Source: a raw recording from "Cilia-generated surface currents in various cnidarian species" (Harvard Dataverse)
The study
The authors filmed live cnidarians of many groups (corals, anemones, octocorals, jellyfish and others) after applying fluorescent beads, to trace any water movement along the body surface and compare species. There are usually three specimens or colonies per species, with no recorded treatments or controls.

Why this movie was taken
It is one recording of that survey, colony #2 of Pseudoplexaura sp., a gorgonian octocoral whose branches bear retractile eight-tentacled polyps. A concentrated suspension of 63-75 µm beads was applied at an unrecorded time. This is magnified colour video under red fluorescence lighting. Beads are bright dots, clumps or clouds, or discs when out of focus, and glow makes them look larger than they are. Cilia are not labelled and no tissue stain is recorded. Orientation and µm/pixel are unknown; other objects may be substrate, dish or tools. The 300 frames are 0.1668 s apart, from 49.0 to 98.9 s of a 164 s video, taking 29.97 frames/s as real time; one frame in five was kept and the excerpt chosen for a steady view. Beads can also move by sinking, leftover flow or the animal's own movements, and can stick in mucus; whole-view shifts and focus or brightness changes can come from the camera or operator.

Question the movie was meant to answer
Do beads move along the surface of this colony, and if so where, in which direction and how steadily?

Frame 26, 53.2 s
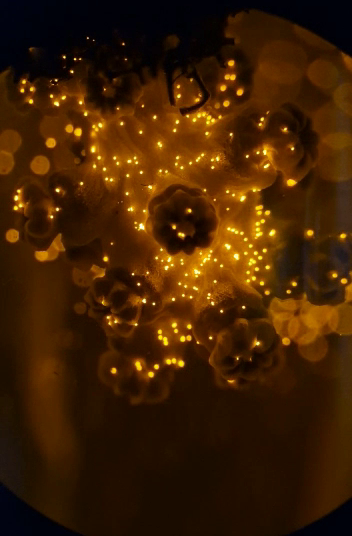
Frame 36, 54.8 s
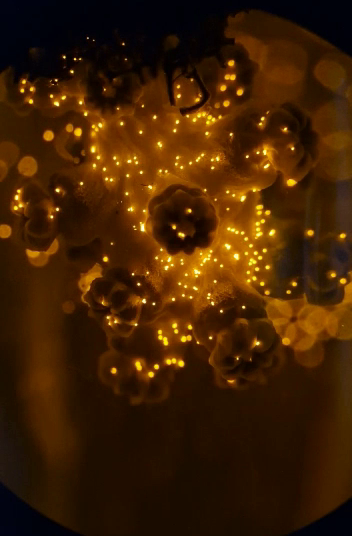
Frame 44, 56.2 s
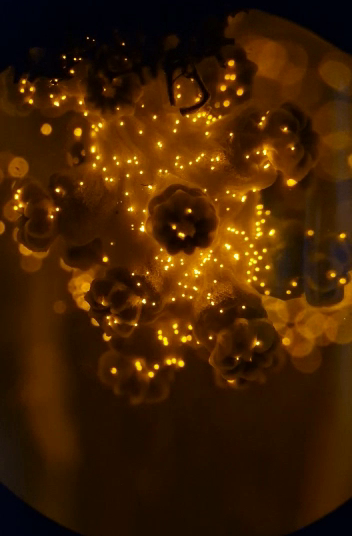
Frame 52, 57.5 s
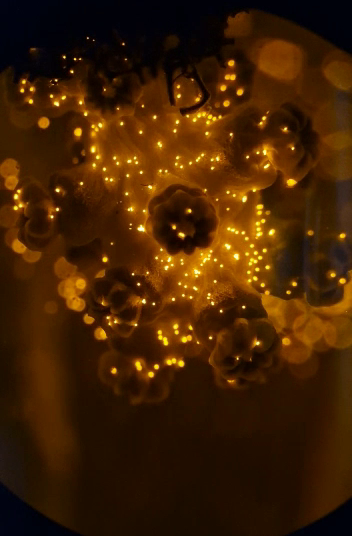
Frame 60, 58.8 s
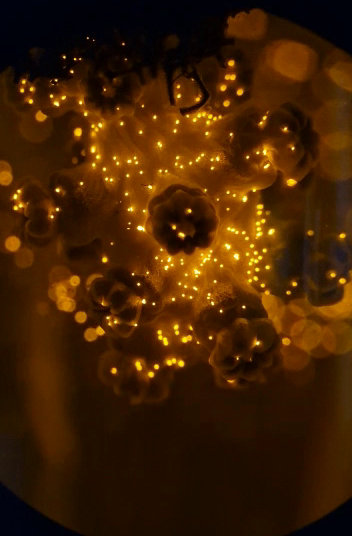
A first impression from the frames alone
Two beads in turn leave a clump, follow the same curved path and return to the polyp margin: a standing near-surface eddy. Seen: beads separate from the clump at about 53-55 s and 60 s, drift outward, turn toward the top of the view and sweep back to the same margin. Two complete the circuit in roughly 23-25 s each, while coenenchyme beads a few bead-widths away stay put. A repeated closed loop is not expected from sinking, sliding or a one-way mucus sheet. Established: cilia on a stony coral make near-surface vortices. Inference: a fixed local driver, perhaps cilia at the junction of polyp and coenenchyme, recirculates water past one patch of a colony whose polyps are drawn in.

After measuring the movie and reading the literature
Fixed whirl beside one closed gorgonian polyp
Beside one closed polyp of a gorgonian coral reported to have no surface cilia and no surface currents, two of the four tracer beads seen leaving a small clump circled for about 23 seconds on the same path and came back, which points to a small standing whirl of water whose cause was not seen.

A gorgonian branch was dusted with beads about 70 µm wide. Most lie still (111 of 149 full-length tracks), and 48 of 52 slow movers outside one patch creep outward at about 0.18 px/s, as passive downslope creep would look. The patch at the left rim of the central closed polyp behaves differently.

Four beads were seen leaving a small clump at the rim. Two of them drift outward at about 1 px/s, turn toward the top of the view and are swept back to the clump, in 22.5 and 24.4 s, as tracks without a gap, on paths 0.65 px apart on average. A third track, already returning when the excerpt opens, may be a separate bead or the second one before it re-emerged. On all three return passes the bead speeds up to about 6 px/s at one spot near (132.5,220) over 30 s. The other two beads do not close a circuit: one turns the opposite way and is still travelling at the end, the other is followed for only 7 s. The clump's centroid makes six clockwise turns, matched by 0.3% of phase-randomised surrogates, though its long axis does not turn steadily.

Could the data handling have made this? The camera is steady, and keeping one frame in five leaves steps of about 1 px, too small to swap beads. Projection does matter. The beads look yellower on the fast leg, so depth may change and the true loop may be tilted; speeds are projected. Excerpting limits the record: the upper loop is documented for 36 s of a 164 s video.

The cause is not seen. Sinking does not bring beads back. Leftover dish flow remains possible: its drift fell from about 5 to 2 px/s while three return peaks held, but the upper loop had no further users as it faded. A fixed local driver is likelier, about 75%. The first reader suggested cilia at the junction of polyp and coenenchyme. The source paper reports no surface current and no extending surface cilia in this genus. That leaves, almost evenly, a ciliated epibiont, none visible, or water pushed out of the closed polyp by its internal cilia. Colony #3 had 160 free movers and no closed loop; colony #1 had too few to test, and so did the other polyps here.

Similar vortices are known in black and stony corals; one on this gorgonian was not found in print. High magnification of the rim, side view and reversible ciliary arrest would decide.

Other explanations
1. Coral-owned local driver, about 37%: water leaking from an incompletely closed polyp and pushed by ciliated gastrovascular lining, or a ciliated patch at the rim missed by sections. For: exactly at the rim, outward stream starts there. Against: no extending surface cilia reported in Pseudoplexaura; no loop among 160 free movers in colony #3.
2. Recirculation driven by leftover dish flow, about 15%. For: off-tissue discs drift at up to 5 px/s, comparable with the loop's peak. Against: that drift falls from 4.7-5.2 px/s (f1-100) to 1.75-2.25 (f201-300) while the peaks stay at 5.8, 6.7, 5.8. The discs are only a proxy, at other depths, and the upper loop is not seen in use after f217, when the drift was lowest, which fits this rival.
3. Mucus strand or mucus-bound clump, about 8%. For: the clump circulates with an 8 s period. Against: single beads separate by about 15 px while neighbours stay.
4. Sinking or sliding alone, <2%: other beads creep outward (48 of 52); these return.
5. Tracking error or different beads returning, <1% for A and B: tracks without a gap. Camera motion excluded.

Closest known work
Nearest: PMC13319206 (opened, passages), black corals with beating epidermal cilia form vortices, counter-rotating between neighbouring polyps in some cases, 0.28 mm in one species. Same form and scale; different group, and cilia seen.
PMC13111671 (opened): these movies; absence of surface flow and surface cilia in Pseudoplexaura. Left as new: one local closed circulation at one polyp rim of that genus, cause unknown.
PMC7200650 (opened, passages): Porites vortices 200-500 µm, absent with cilia arrested; stony coral.
PMC6189993 (opened, passages): Vorticella paired eddies set by nearby walls; no coral.
PMC10038146 (abstract only): ambient recirculation in gorgonian colonies, not animal-driven.
PMC4169935 (Shapiro 2014): could not be opened.

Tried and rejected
Camera drift and repeated frames. Bead swap. Sinking or downslope creep. Fading dish flow as simple driver (less likely, not excluded). Visible epibiont: none. The 'curved track' list mostly picked jitter; replaced by a closed-loop criterion. Against the reading: 2 of 4 departing beads were not seen to return; no loop use after f217; the long axis of the clump does not turn steadily; the 8 s cycle is irregular after about f130; two faint objects nearby at (121,201) and (116,202) drift outward and down-screen but not along the loop. In a check one control region gave no values and one held a moving bead; better controls in a check. The claim that the site is unique was weakened after counting free beads.

